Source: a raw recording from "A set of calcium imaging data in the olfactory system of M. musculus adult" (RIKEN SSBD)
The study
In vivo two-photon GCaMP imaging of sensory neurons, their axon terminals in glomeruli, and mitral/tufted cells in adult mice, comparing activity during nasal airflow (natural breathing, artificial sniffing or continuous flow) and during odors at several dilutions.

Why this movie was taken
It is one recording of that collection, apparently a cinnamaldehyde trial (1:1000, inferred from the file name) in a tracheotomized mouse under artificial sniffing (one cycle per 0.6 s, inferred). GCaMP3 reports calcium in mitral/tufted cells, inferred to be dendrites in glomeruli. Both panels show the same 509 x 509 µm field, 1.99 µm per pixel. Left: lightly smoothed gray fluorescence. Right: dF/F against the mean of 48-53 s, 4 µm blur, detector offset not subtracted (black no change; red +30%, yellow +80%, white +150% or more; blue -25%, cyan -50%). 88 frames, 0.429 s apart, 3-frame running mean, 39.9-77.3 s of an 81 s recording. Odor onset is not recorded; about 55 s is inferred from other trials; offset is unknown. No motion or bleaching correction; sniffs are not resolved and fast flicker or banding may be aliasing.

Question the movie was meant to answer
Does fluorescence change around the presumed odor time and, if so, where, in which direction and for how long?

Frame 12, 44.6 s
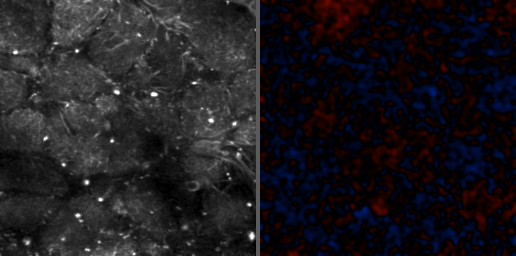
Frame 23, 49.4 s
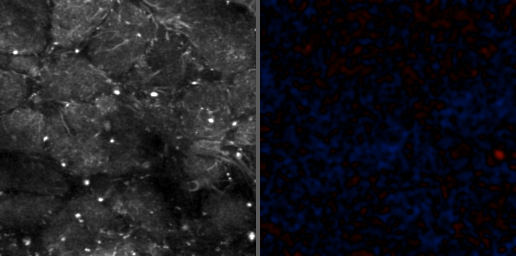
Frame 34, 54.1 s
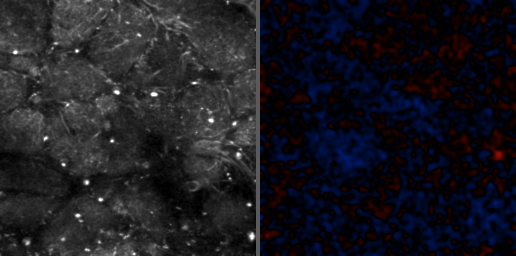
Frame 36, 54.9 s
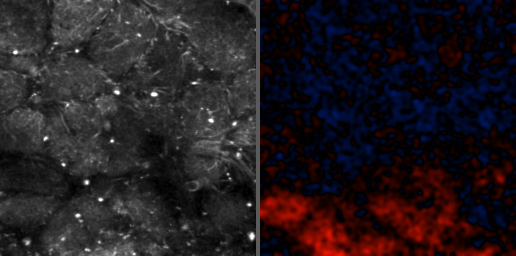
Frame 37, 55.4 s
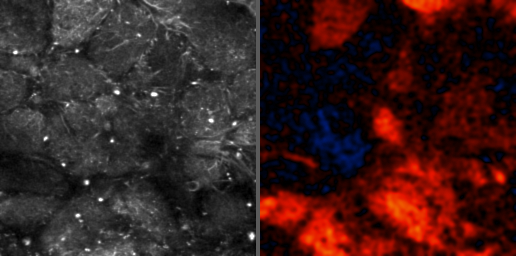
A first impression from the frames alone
Tufts that fall below reference after the odor are among those with visible spontaneous rises before it, and undershoot does not scale with odor excitation. Seen: the streaked tuft is raised at 39.9, 41.6, 44.6-45.1 and 52.4 s. The upper-border patch is raised around 40.8-43.8 s, and the right-edge tuft at 43.8 s. After the odor these are the three most clearly depressed places, still low at 77.3 s. The strongly excited lower and small central tufts return near reference with little undershoot, and the stronger upper-edge tuft undershoots only weakly. The upper-border patch was barely driven by the odor and falls only from about 71 s. Known: airflow and intrinsic bursting can sustain basal mitral/tufted activity. Inference: the undershoot may be loss of ongoing activity, so it would appear only where there was activity to lose, rather than fatigue in proportion to the response. Slow decline or bleaching is a rival, because two of these sites were already falling before the odor.

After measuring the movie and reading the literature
Restless glomeruli often dim most after odor
In three odor trials from one mouse, the four of 22 bulb regions that ended most clearly below their starting brightness were all among the more restless half beforehand, but seven equally restless regions did not fall that far, and a slow decline already under way before the odor could account for much of the link.

The deciding controls cannot be run here: blank trials, stopped airflow, sensory-terminal imaging and a long baseline for the slow decline. The one drift test I could run came out against the proposal.

When cinnamaldehyde ends, parts of this olfactory-bulb field sink below rest. The first reader proposed that the sinking tufts were already active and lose that activity, rather than tiring in proportion to their response.

The sightings are real. Before the odor, the streaked tuft, upper-border patch and right-edge tuft rise about 4-9% at the stated times, above ROI noise. Afterwards they are the three lowest of 22 regions, at about -9, -10 and -18% in the main movie. The undershoot map repeats in both other trials.

Counting tempers the rule. All four regions ending below -5% belong to the more restless half, but seven of the eleven restless regions do not fall that far. The most restless one, and the glomerulus directly above the patch, end at baseline. So restlessness seems to accompany a deep fall but does not ensure it.

Fluctuation measured in the other two trials predicts the fall better than odor response across the field (tile rho -0.37 to -0.54 against -0.19 to -0.30). Within excited regions, however, odor response predicts at least as well, so undershoot does scale with excitation there, on only seven to nine regions.

Slow decline is the serious rival. Extrapolating each region's pre-odor slope removes the fluctuation link altogether, though a 14 s slope carried more than 20 s forward is a crude correction. The slope nearly reproduces the streaked tuft and patch endpoints in the main movie. It does not explain everything: the right-edge tuft falls two to seven times too far, the patch is at or above reference at 64-67 s and drops later in all three trials, and some tufts recover. Bright puncta change by a median of only 1-2%.

Processing could contribute: the detector offset favours bright sites, brightness itself correlates with the fall, axial focus was not measurable, and three-frame averaging with 0.6 s sniffs may leave aliased flicker in the streaked tuft.

Seen: a repeatable undershoot map concentrated in restless regions of one field. Untested: firing, tonic activity and cause. The nearest paper opened, PMC13116878, describes a basal glomerular map that permits decreases; only the comparison of basal fluctuation with post-odor undershoot would be new. The source article could not be read. I rate loss of ongoing activity the leading reading at about one in three, not established.

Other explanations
(1) Slow decline, bleaching or state drift, about 25%. For: ROI slope correlates 0.40-0.66 with post level, above fluctuation in trial 3 (0.66 versus 0.62), below it in trial 1 and main; extrapolation nearly matches the streaked tuft (-8.1 predicted, -8.6% seen) and patch (-10.1, -9.6%) in main; removing it abolishes the fluctuation link; the patch is still falling at the end of main (-7.7%/10 s). Against as sole cause: right-edge falls 2-7 times too far; the patch is at or above reference at 64-67 s; late recovery is clear in streaked (trial 1), upper-edge (trials 1, 3) and right-edge (main), though absent in streaked and upper-edge in main; bright puncta change by a median of only -1 to -2% (139 puncta).
(2) Fatigue, afterhyperpolarisation or sensory adaptation, about 25%. For: evoked response predicts undershoot at least as well as fluctuation among excited ROIs, and better in main after extrapolation is removed (-0.50). Against: upper-edge is driven most yet falls 5-6%; the patch is not excited.
(3) Targeted delayed inhibition, about 10%. Untestable here.
(4) Motion, focus or processing, about 5%. In-plane shift at most 0.5 px, axial shift not measurable; one of five hand-checked puncta fell 9% in main and p1 about 5%, puncta IQR about -9 to +3%. F0 correlates with the fall (-0.42 to -0.56), and undocumented offset favours bright sites.

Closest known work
Nearest: PMC13116878 (passages opened): stable glomerulus-specific basal activity map in awake mice, driven by cholinergic input and by endogenous and airflow-evoked sensory firing, permitting graded decreases. Same: basal level gives room for decreases. Differs: awake, ratiometric sensor; in the passages read no test of basal fluctuation against post-odor undershoot. That test is all that is left as new.
PMC8059884 (passages opened): overtly suppressive mitral/tufted responses often accompany glutamate falling below baseline. Same: loss of drive as cause. Differs: measured up to 0.5 s after offset.
PMC3166066 (passages opened): spontaneous bulb firing not mainly driven by receptor neurons in rat.
PMC11908152 (passages opened): excited and suppressed glomeruli in one field, during odor.
PMC4585128 (passages opened): minutes-long habituation of later responses.
PMC3610170 (passages opened): higher resting fluorescence when awake.
PMC8127944, PMC13488935 (keyword passages): nothing matching. PMC5719977: no passages returned.

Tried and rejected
Lag-3 autocovariance as fluctuation measure: weaker than half-tile covariance (12-px tiles, post: -0.11, -0.11, -0.21; 20-px tiles -0.18, -0.23, -0.42). Reported because it is less favourable; detrending a short window may bias it. Sniff aliasing: the 0.57-0.77 Hz band holds 3-54% of pre-odor power, over half for the streaked tuft in main, so that tuft's flicker may be aliased sniffing. Reference window: using 40-48 s instead of 48-53 s strengthens the link (-0.66 to -0.69), but this reference also absorbs the pre-odor decline, so it is not independent support. The 3-frame mean and the 38 s excerpt hide fast events and any full recovery or earlier baseline drift. ROIs were drawn after seeing the maps, so ROI p values are indicative only.

